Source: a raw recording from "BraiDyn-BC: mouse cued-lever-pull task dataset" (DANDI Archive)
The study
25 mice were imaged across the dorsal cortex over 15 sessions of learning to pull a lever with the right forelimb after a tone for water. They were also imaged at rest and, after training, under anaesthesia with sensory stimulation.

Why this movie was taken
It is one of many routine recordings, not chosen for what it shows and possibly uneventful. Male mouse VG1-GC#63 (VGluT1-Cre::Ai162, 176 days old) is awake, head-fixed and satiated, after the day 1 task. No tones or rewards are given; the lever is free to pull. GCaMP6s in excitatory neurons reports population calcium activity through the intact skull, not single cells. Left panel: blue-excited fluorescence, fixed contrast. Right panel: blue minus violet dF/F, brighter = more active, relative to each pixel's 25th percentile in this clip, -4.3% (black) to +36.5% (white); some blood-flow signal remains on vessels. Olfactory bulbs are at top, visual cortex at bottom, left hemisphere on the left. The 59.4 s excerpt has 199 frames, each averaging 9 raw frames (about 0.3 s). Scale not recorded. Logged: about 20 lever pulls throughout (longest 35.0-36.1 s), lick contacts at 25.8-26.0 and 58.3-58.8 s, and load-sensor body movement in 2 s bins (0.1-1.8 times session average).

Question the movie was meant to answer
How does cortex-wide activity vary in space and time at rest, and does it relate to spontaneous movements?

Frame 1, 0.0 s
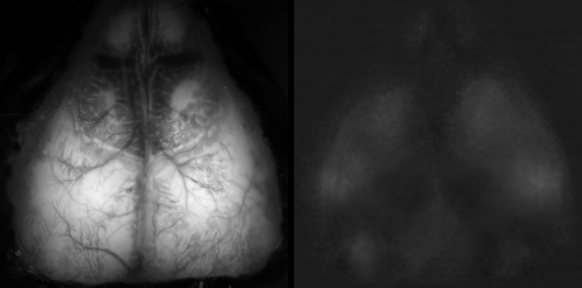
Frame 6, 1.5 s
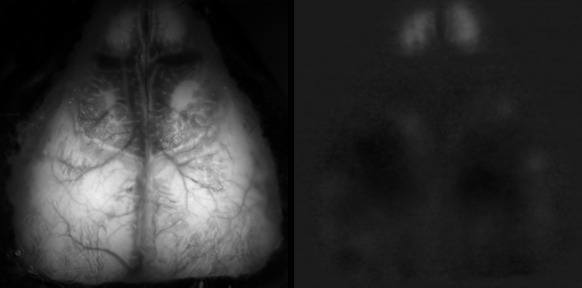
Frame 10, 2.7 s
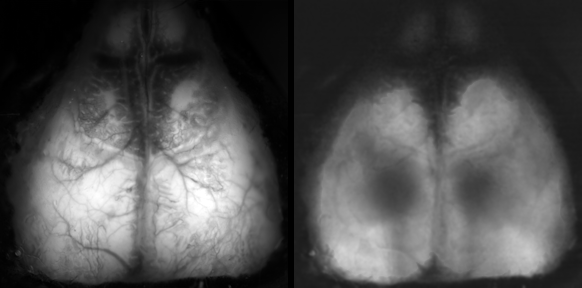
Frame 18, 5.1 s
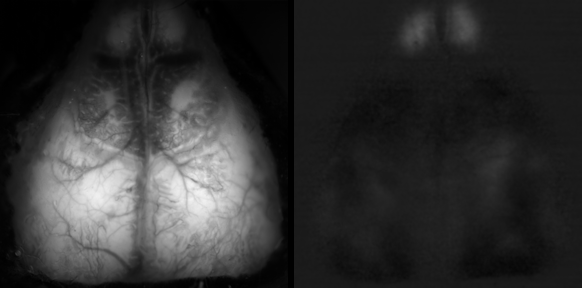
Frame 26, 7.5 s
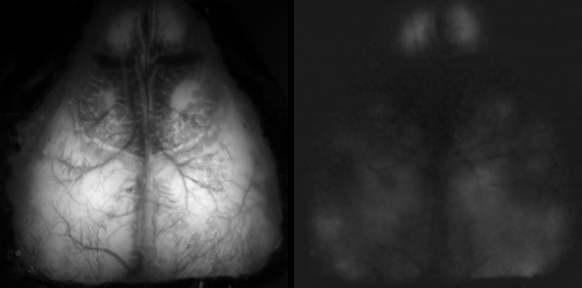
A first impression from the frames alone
About 22 abrupt cortex-wide bursts per minute in a resting mouse, tied to lever pulls but not requiring them. Frames show both hemispheres jumping from at or below baseline to strong activity within one or two 0.3 s frames, then draining into a trough, every 0.9 to 4.5 s. According to the notes, 18 of 20 pulls fall beside a frontal surge, yet seven bursts (2.7, 15.0, 19.8, 28.2, 43.2, 45.9, 46.8 s) have no pull and mostly low body movement. Interictal-like events are known in some GCaMP6 lines. Against that reading here, visual cortex takes part, the spatial pattern varies, and some events stay frontal. Inference: either discharges that sometimes jerk the forelimb, or very strong movement/arousal responses. Which one matters for using this animal as resting data.

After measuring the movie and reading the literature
Brief cortex-wide flashes with tiny jerks
In one awake mouse nearly the whole cortical surface flashed 21 times in a minute, each time for under a second; 14 flashes came with a lever pull, and the other seven came with an equally tiny shift of the image, so they may be epilepsy-like discharges or normal responses to small twitches, which these data cannot separate.

What could not be tested comes first: no field recording, EMG, video or 30 Hz signal was available, so neither discharge nor cause is shown. One runnable test went against the movement-free reading: all seven bursts without a pull coincide with a small residual image displacement (0.09-0.23 px; mean 0.141 against 0.050 by time shift), as pull bursts do (0.119). The tracker detected a planted 0.08 px shift and stayed near 0.01 px on a still synthetic brain. The authors' own alignment might leave some of this displacement, so it is evidence for a jerk, not proof.

The bursts themselves are solid. In mouse #63 at rest, 21 tall narrow events occur in 59.4 s, and 20 of 21 cover over 95% of the cortical mask. The uncorrected blue signal agrees and the olfactory bulbs do not step. Visual cortex exceeds frontal cortex in 17 of 21. Fourteen of 21 begin within 0.35 s of a pull, against 22% by chance; seven do not. Five of 20 pulls have no such burst.

They are frequent in 2 of 6 movies, both from this mouse: 13 events in the task on day 7, but only two on day 2. Mouse #61 has three weak ones; mouse #73 has none and one. Short pulls accompany median rises of 19.6 and 21.9% in the two burst movies, 8.3% on day 2, 4.2% in #61 and 6.5-7.3% in #73, although two short pulls in #73 reach 14.7 and 18.5%. The load sensor does not help: jumps do not follow it in any movie, and my earlier use of rho -0.39 is withdrawn.

The nearest known paper, Steinmetz 2017, describes events with this shape, rate and spacing in some GCaMP6 mice, including one of five with a VGluT1 driver and another reporter. Those events are usually weak in visual cortex and without obvious behaviour, unlike these. Normal mice make spontaneous body twitches with cortical responses. I therefore put interictal-like discharge and strong normal twitch response at about 45% each. Pull and burst begin within one frame, so order is unknown.

What remains new is small: one of three mice viewed shows this cluster, while the source paper states that its animals showed no aberrant short, large activity (its Fig. S2 was unavailable). The practical point is narrow: check the 30 Hz signals and video of this mouse before using these sessions for resting correlations or pull-aligned averages.

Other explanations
1. Normal twitch/arousal response (about 45%). For: pulls or displacement at bursts (14 of 21 and 7 of 7), and published spontaneous whole-body twitches with pupil dilation; many areas rise with pulls in the source paper. Against: size compared with two other mice, though only three mice were seen and pull force is unknown. My draft used lower load-sensor movement in burst bins (rho -0.39, p 0.03) as evidence against this rival; I withdraw it. It is one of 18 uncorrected correlations, sharp jumps do not follow the load sensor in any of the six movies, bins are 2 s, and mean activity versus movement in this movie is +0.27 (p 0.16).
2. Discharge-driven jerks: same evidence as the displacement, opposite order. Pull onset is -0.2 to +0.2 s from the bright frame, so order is unresolved.
3. Mixture of discharges and ordinary motor surges, e.g. the wider frontal event at 25.5 s (1.48 s): plausible and contained within 1 and 2.
4. Low-arousal synchronous waves, about 5%: satiated rest fits, but 13 events in the task do not.
5. Artefact, about 5%. Bulbs do not step at bursts (+0.37%, p 0.31); uncorrected blue agrees; a 0.1-0.2 px shift is unlikely to give a smooth 10-20% rise (inference). The authors aligned frames on blue images, so a burst might bias their correction and leave false displacement; my still-brain control tests only my tracker.

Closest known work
Nearest: PMC5604087 (opened), Steinmetz 2017. Same: tall narrow cluster, rate, spacing, bilateral. Slc17a7 (VGluT1)-Cre: 1 of 5 with Camk2a-tTA;Ai93, 0 of 7 with Ai95; GCaMP6s reporter Ai94: 1 of 4. Ai162 is not in its incidence table. Differs: 17 of 21 visual-dominant and locked to pulls or displacement.
PMC5550430 (opened): drug-induced interictal events, 13.4/min, median 0.5 s, focal in visual cortex.
PMC13326863 (opened): normal spontaneous whisker/body twitches; supports the rival.
PMC12307678 (opened): source, denies such activity.
PMC7324787 (opened): no matching text. PMC9671502 (not opened): activity before self-initiated pulls.
Left as new, if anything: one mouse of this cross with frequent tall narrow events despite the paper's statement. Searches on Ai162 found no report.

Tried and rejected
Light change: bulbs do not step. Violet subtraction: raw blue agrees. Repeated frames: none consecutive; saturation at most 3.2% of pixels. Chance pull coincidence: rejected. Threshold choice: contrast with other mice persists. Frontal-to-visual wave: no consistent lag at 0.3 s in this movie. Deep trough: not found. All mice: rejected, 2 of 3 have few or none.
Motion: my first tracker missed a planted 0.08 px shift in a check, so its numbers, including '0.25 px at most', are withdrawn. A replacement found the planted shift (0.084-0.088 px) and little in a still synthetic brain (0.009-0.011 px). It reversed my draft's claim that motion was unimportant.
Averaging nine raw frames widens and lowers events and hides order; it cannot create repeated 10-20% jumps, but prevents a test of the published width. The percentile baseline shifts levels, not jumps. One 59.4 s excerpt of a 10 min session may be unrepresentative, so rates are for this clip only. Clips differ in state and age, so mouse comparisons are descriptive.

